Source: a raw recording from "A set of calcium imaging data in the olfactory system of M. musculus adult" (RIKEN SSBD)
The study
In vivo two-photon GCaMP imaging of sensory neurons, their axon terminals in olfactory bulb glomeruli, and mitral/tufted (M/T) cells in adult mice, comparing activity during nasal airflow and during odors at several dilutions.

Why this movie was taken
It is one trial of a concentration series (butyric acid and 'Hex') and was not chosen for what it shows. A living, tracheotomized mouse with GCaMP3 (brighter when calcium rises) in M/T cells, inferred to be dendrites in glomeruli, gets 'Hex' (hexanoic acid or hexanal; name and 1:100 dilution inferred from the label). Artificial sniffing, one cycle per 0.6 s (inferred). Stimulus times are not recorded; onset at about 55 s is inferred from sampled trials of the series, and the odor's end is not given. Both panels show the same 497 x 24 µm strip, 0.66 µm per pixel. Top: lightly smoothed fluorescence, fixed contrast. Bottom: dF/F against the 48-53 s mean, blurred 4 µm; black no change, red +30%, yellow +80%, white +150% or more, blue -25%, cyan -50%. 208 frames, 0.106 s apart, each the mean of 3 scans, cover 48.0-69.8 s of a 73 s recording. No motion or bleaching correction; detector offset not subtracted.

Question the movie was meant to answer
Does M/T cell fluorescence change around odor presentation at this dilution and, if so, where, when, in which direction and with what relation to the sniff cycle?

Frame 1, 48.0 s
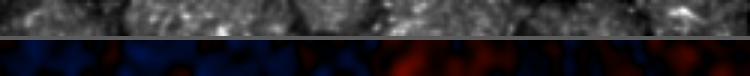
Mitral and tufted cells, the output neurons of the olfactory bulb, each send a primary dendrite into a glomerulus, where its tuft receives glutamate from sensory axons that share one odorant receptor. The strip crosses about five or six mottled GCaMP3-bright territories separated by darker gaps, probably neighbouring glomeruli filled with tuft dendrites and bounded by periglomerular tissue. Depolarization opens calcium channels in such tufts and brightens the reporter, while local interneurons can restrain firing and lower resting calcium. In other work, airflow alone also drives some glomeruli, because many sensory neurons respond to mechanical force as well as to odor. The experiment asks how the odor, inferred to arrive near 55 s, changes activity on top of this sniff-driven background, and whether each glomerulus is excited, suppressed or left alone.

For now the dendrites are in their pre-odor state, with no strong response anywhere. Calcium signal sits modestly above its baseline mean in the broad territory just past mid-strip and in patches at one end, and slightly below it in the territories toward the other end. These differences could reflect glomeruli at different phases of the sniff cycle, but one frame cannot separate that from noise or slight tissue movement.

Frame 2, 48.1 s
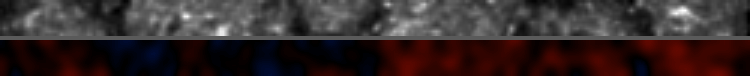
Calcium signal in the tufts is slightly higher than a tenth of a second ago, and the rise spans several glomeruli rather than one. The territories from just past mid-strip to the far end now sit modestly above their baseline mean, and the territory at the opposite end has gone from slightly below to slightly above it. The territory next to that one and part of its neighbour stay at or just below baseline.

With the odor not expected for about 7 s, a shared rise like this would fit a breath of air driving many sensory axons at once, with the laggards receiving weaker or later input. The interval is about one-sixth of a sniff cycle, short for GCaMP3, so the reporter would show only part of such a rise. A small shift in tissue depth could also brighten several glomeruli together; repetition every 0.6 s would favour sniffing, although ventilation-linked movement could repeat too.

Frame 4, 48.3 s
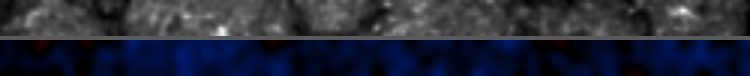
Calcium signal falls back across nearly all the glomeruli within about 0.2 s, consistent with tufts passing from the peak to the trough of a shared sniff-driven cycle. The glomeruli past mid-strip lose their modest elevation first, returning close to their mean, while the end territory on the other side stays slightly raised. By 48.3 s almost the whole strip sits a little below baseline. Because that baseline averages several sniffs, the dip need not mean active inhibition; less sensory input between inhalations would probably be enough, as calcium is pumped out and the reporter unbinds it.

The fall is brisk for GCaMP3, which typically decays over several hundred milliseconds, so some shared movement in depth could add to it. The dim gaps between glomeruli darken by a few percent too, but they are narrow enough to be blurred together with their neighbours, so this does not show movement. Bright landmarks stay in place, which argues against a large sideways shift.

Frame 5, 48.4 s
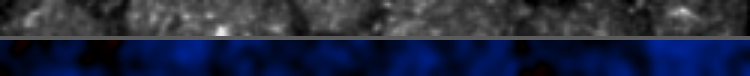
The tufts sink further into the low part of the presumed sniff cycle, and every glomerulus loses a little more calcium, the far-end one most. Its signal drops from about 6% to 13% below its mean, while the others end only about 4-9% below theirs. The far-end territory was about 8% above its mean at 48.1 s, so it has made the largest swing of the strip, and its tufts may receive the strongest airflow-driven input.

The dip now follows the glomeruli more closely, since the widest dim gap is back near baseline. That fits calcium clearing from tuft dendrites better than uniform dimming, but the unsubtracted detector offset also shrinks fractional changes in dim tissue, and local movement in depth remains possible. The low comes about half a cycle after the high near 48.1 s; a rebound by about 48.7 s would support sniff coupling.

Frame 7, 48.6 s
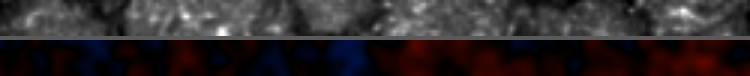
The tufts rebound as sniff coupling predicted: calcium signal climbs out of its trough within about 0.2 s, roughly 0.6 s after the similar state at 48.0 s. The far-end glomerulus recovers most of its dip first, then joins the broad territory just past mid-strip in rising modestly above its mean. The far-end tufts have now made a large swing both down and up, probably because airflow drives their sensory axons, and through them the mitral/tufted dendrites, more strongly.

The glomeruli toward the other end return only to about their mean, and the small one just before mid-strip stays slightly below. This split resembles the one at 48.0 s, so these territories may receive weaker or later input during each sniff. A difference between neighbours is harder to explain by the whole tissue moving in depth, but ventilation could still shift it locally at the same rhythm. One cycle is suggestive; further repeats are needed.

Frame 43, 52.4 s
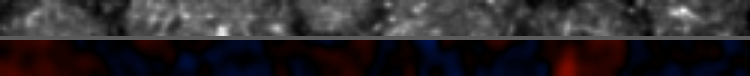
The tufts are still in their pre-odor state: over about 4 s the resting calcium signal has not drifted, and the strip keeps cycling modestly around its mean. The latest cycle runs from a shared high at 51.7 s to a trough at 52.0 s and back to a high by 52.2-52.3 s, close to the 0.6 s sniff period.

Timing differs between glomeruli. The far-end tufts again swing most widely, by about 10% either way, while the end glomerulus on the opposite side dips and recovers about 0.1 s late and is still raised at 52.4 s, which favours later over merely weaker input. Its neighbour, earlier grouped with it, moves with the main rhythm. The small mid-strip glomerulus barely dips. In the territory before the far end, a small patch rises at 52.2-52.3 s and is still raised at 52.4 s, perhaps a local dendritic event.

Staggered phases and unequal swings support airflow-driven input. The climb from trough to high takes only about 0.2 s, quick for GCaMP3, so pump-linked movement in depth may still contribute; sideways movement is too small to matter, and a tracheotomized mouse need not breathe in time with its nasal airflow.

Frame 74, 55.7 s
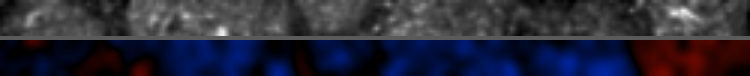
The tufts have probably begun responding to the odor, and their glomeruli now diverge. The far-end glomerulus is excited: from about 10% below its mean at 55.1 s, calcium climbs to roughly 25% above it at 55.3 s, falls back to about baseline by 55.6 s and rises again by 55.7 s. This larger swing keeps the sniff rhythm, so inhaled odor probably drives its sensory axons in pulses.

At the same moment the neighbour of the opposite-end glomerulus, which had pulsed to about 12% above its mean at 54.6 s, and the small mid-strip glomerulus nearly lose their sniff pulses and stay about 3-8% below their means. The glomerulus before the far end also stays low. Loss of the pulse itself points to weakened sensory drive, or inhibition strong enough to block it; in other work, suppressed mitral/tufted calcium was nearly always accompanied by reduced glutamate input, with little sign of lateral inhibition [PMC8059884]. The broad territory past mid-strip is different: it was already sinking to about 5% below its mean from 52.8 s, before the expected onset, and still pulses, so its low state is not clearly an odor effect and could include slow depth drift or bleaching. The opposite-end glomerulus stays near its mean.

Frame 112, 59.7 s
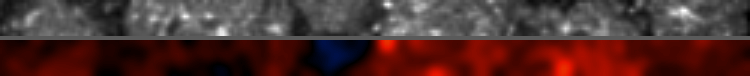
The tufts have moved into a different state: most glomeruli are now excited rather than lowered. In the broad territory past mid-strip and the one before the far end, calcium pulses weakly at 55.9-56.0 s, then climbs from about 56.5 s onto a raised floor and stays there. By 59.3 s even the sniff trough lies about 5-7% above the mean, and the peak at 59.6 s reaches about 20% in the broad territory and 28% in the other. The far-end tufts pulse to about 27-34% throughout, on a similar raised floor. Their pulses keep their pre-odor timing, while those of the broad territory now come nearly 0.1 s later. The opposite-end glomerulus joins in more weakly, holding about 8% above its mean.

The neighbour of that glomerulus recovers gradually to slightly above baseline. Only the small mid-strip glomerulus stays low for most of the cycle, touching its mean at the peak, which favours reduced drive or local inhibition there. The late excitation starts more than a second after the far-end response, while those pulses continue undiminished, so the odor is probably still present; slowly facilitating sensory input, which other work has recorded as glutamate release onto mitral/tufted dendrites [PMC8059884], or calcium building up over sniffs fits better than rebound after odor removal. Small bright spots beside the mid-strip gap and before the far end have also become brighter, so a slight depth shift may contribute.

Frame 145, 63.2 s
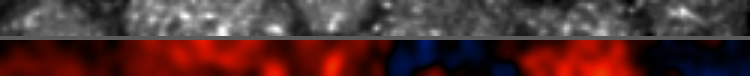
The glomeruli change states abruptly around 61-62 s, so the tuft response switches over seconds rather than simply fading. The far-end tufts make their last excited pulse, about 26%, at 61.3 s; the next pulse fails to rise above the mean by 61.9 s, and afterwards they swing between about 18% below it and 2% above. As they stop, other tufts switch on. The neighbour of the opposite-end glomerulus, already creeping up since 59.5 s, jumps to about 23% at 61.2 s and 35% at 61.9 s, then settles near 18% by 63.2 s. The small mid-strip glomerulus leaves its low state and reaches about 16% by 61.9 s. The glomerulus before the far end makes its largest pulse, about 43%, at 61.3 s and stays excited, while the broad territory past mid-strip slides from about 17% above its mean at 61.4 s to below it from about 62.7 s.

The tight timing suggests that the odor ended near 61 s: tufts it drove directly would lose input, while others would be released from suppression or show an offset response like those known in juxtaglomerular neurons [PMC3578271]. The odor's end is not recorded, so this is an inference, and the neighbour's early creep suggests that a slow build-up also contributes. Oblique dendrite-like streaks brighten in the two newly raised glomeruli; these may be individual active dendrites, though a depth shift is not excluded. Sharp, opposite-going glomerular boundaries argue against simple tilt or bleaching.

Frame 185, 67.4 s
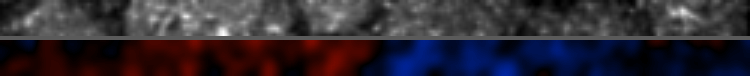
The excitation has worn off, and most tufts are returning to sniff-driven cycling, but one broad territory remains lowered. The small mid-strip glomerulus and its neighbour hold their raised calcium until a last pulse of about 17-20% at 64.2-64.3 s, then drop together to within a few percent of baseline by 64.6 s. The glomerulus before the far end falls to its mean by 64.0 s and lies about 6-8% below it from about 65.4 s, nearing its mean only at the peaks. The neighbour then cycles around its mean again, from about 5% below at 67.0 s to 12% above at 67.3 s. The oblique streaks that had brightened in it have mostly faded along with the calcium, which fits activity in particular dendrites better than a lasting depth shift; those in the small glomerulus fade less.

The far-end tufts again swing in full, but on a lowered floor, from about 17% below their mean to 3% above it. The opposite-end glomerulus again lags slightly, reaching its trough about 0.1 s late at 67.1 s. The broad territory past mid-strip pulses in step yet stays about 10% below its mean on average and does not rise above it even at the peaks. This probably reflects lasting inhibition or reduced sensory drive, though slow depth drift or bleaching could contribute.

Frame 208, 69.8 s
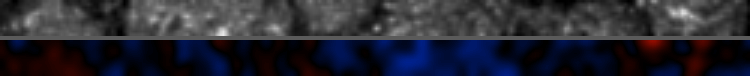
The tufts have nearly finished returning to their pre-odor rhythm, with sniff-driven pulses again centred close to baseline in all but one territory. The far-end glomerulus has regained its lost calcium: its floor rises over several sniffs, and it now swings from about 12% below its mean at 69.4 s to 11% above it at 69.6-69.7 s. The glomerulus before it lifts more slowly, still averaging about 5% below its mean at 69 s but reaching about 5% above it at 69.7 s. The small mid-strip glomerulus makes one more pulse, about 12% at 68.5 s and strongest along its oblique streak, before its elevation disappears and it barely cycles. The opposite-end tufts still lag, staying slightly raised at 69.8 s as others fall.

The broad territory past mid-strip pulses in step but stays below its mean even at its peak, 3% below at 69.7 s. Its sensory drive therefore probably persists on a lowered floor, from lasting inhibition or reduced input. Recovery next door makes general bleaching unlikely, though local depth drift remains possible. Overall, the tuft responses changed sign over seconds and differed between glomeruli, while the sniff rhythm persisted; a single trial cannot prove the odor caused them.

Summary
Mitral and tufted cells receive input from odorant-receptor-matched sensory axons in glomeruli, and local interneurons shape their output. Before the odor (48.0-54.9 s), tuft calcium cycled every 0.6 s, by about 4-10% depending on the glomerulus, probably driven by airflow. Near 55.2 s the glomeruli diverged: the far-end tufts pulsed to about 25% above their mean, while the small mid-strip glomerulus and its neighbour toward the opposite end nearly lost their pulses and dipped. From about 56.5 s the broad territory past mid-strip and the glomerulus before the far end rose onto an excited, still pulsing floor, peaking near 20% and 30%. Around 61-62 s the states switched. The far-end excitation stopped after 61.3 s, the glomerulus before it reached its maximum of about 43% and then declined to its mean by 64 s, and the small glomerulus and its neighbour became excited, the neighbour to about 35%, until about 64.5 s. The broad territory sank below its mean from about 62.7 s and stayed there. By 69.8 s the other tufts again cycled close to baseline, a largely reversible response whose sign depended on both glomerulus and time.

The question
Largely answered. Tuft calcium changes in both directions, glomerulus by glomerulus: far-end excitation at 55.2-61.3 s with simultaneous dips elsewhere, slower excitation past mid-strip from 56.5 s, late excitation in two others at about 61-64.5 s, and undershoots afterwards. Excitation rides on the sniff rhythm, which persists throughout, although pulses in the broad territory come nearly 0.1 s later during the odor; the early dips flatten the pulses. Other trials of the same strip support an odor cause. 'Hex' at 1:900 and 1:8100 gives the same glomerular sequence, whereas butyric acid at 1:8100 excites the small mid-strip glomerulus from about 55.2 to 61 s and drives the far-end tufts briefly up, then to about 37% below their mean with no sniff pulses left. Selective loss of pulses in one glomerulus is hard to explain by tissue movement. Stimulus times and a blank are still missing, and the detector offset makes true fractional changes larger than stated. The broad territory's decline before onset shows that slow drift is not excluded, although sideways movement is negligible.

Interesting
1. Around 61 s the far-end tufts switch off as the small glomerulus and its neighbour switch on, and the two other 'Hex' trials repeat this. The odor may have ended, releasing suppressed tufts or triggering offset responses, which are known in juxtaglomerular neurons [PMC3578271]. The timing is clear; the cause is a guess, because the neighbour begins creeping up before 61 s. Varying odor duration with logged valves would test it.

2. Sniff timing differs between glomeruli. The opposite-end tufts lag by about 0.08 s before the odor and 0.05 s afterwards, and the broad territory's pulses are delayed only while it is excited. Receptor sensitivity, airflow path or the circuit could set these phases. Confidence is moderate, since the lags are about one frame. Faster imaging at several sniff rates, with a calcium-insensitive reference, would test it.

3. The broad territory still pulses at 69.8 s while averaging about 11% below its mean. The other two 'Hex' trials end with the same lowering, whereas after butyric acid it lies above its mean, so drift alone is unlikely. Tonic inhibition is possible, but in other work mitral/tufted suppression nearly always accompanied reduced glutamate input [PMC8059884]. Simultaneous glutamate and calcium imaging would separate these.

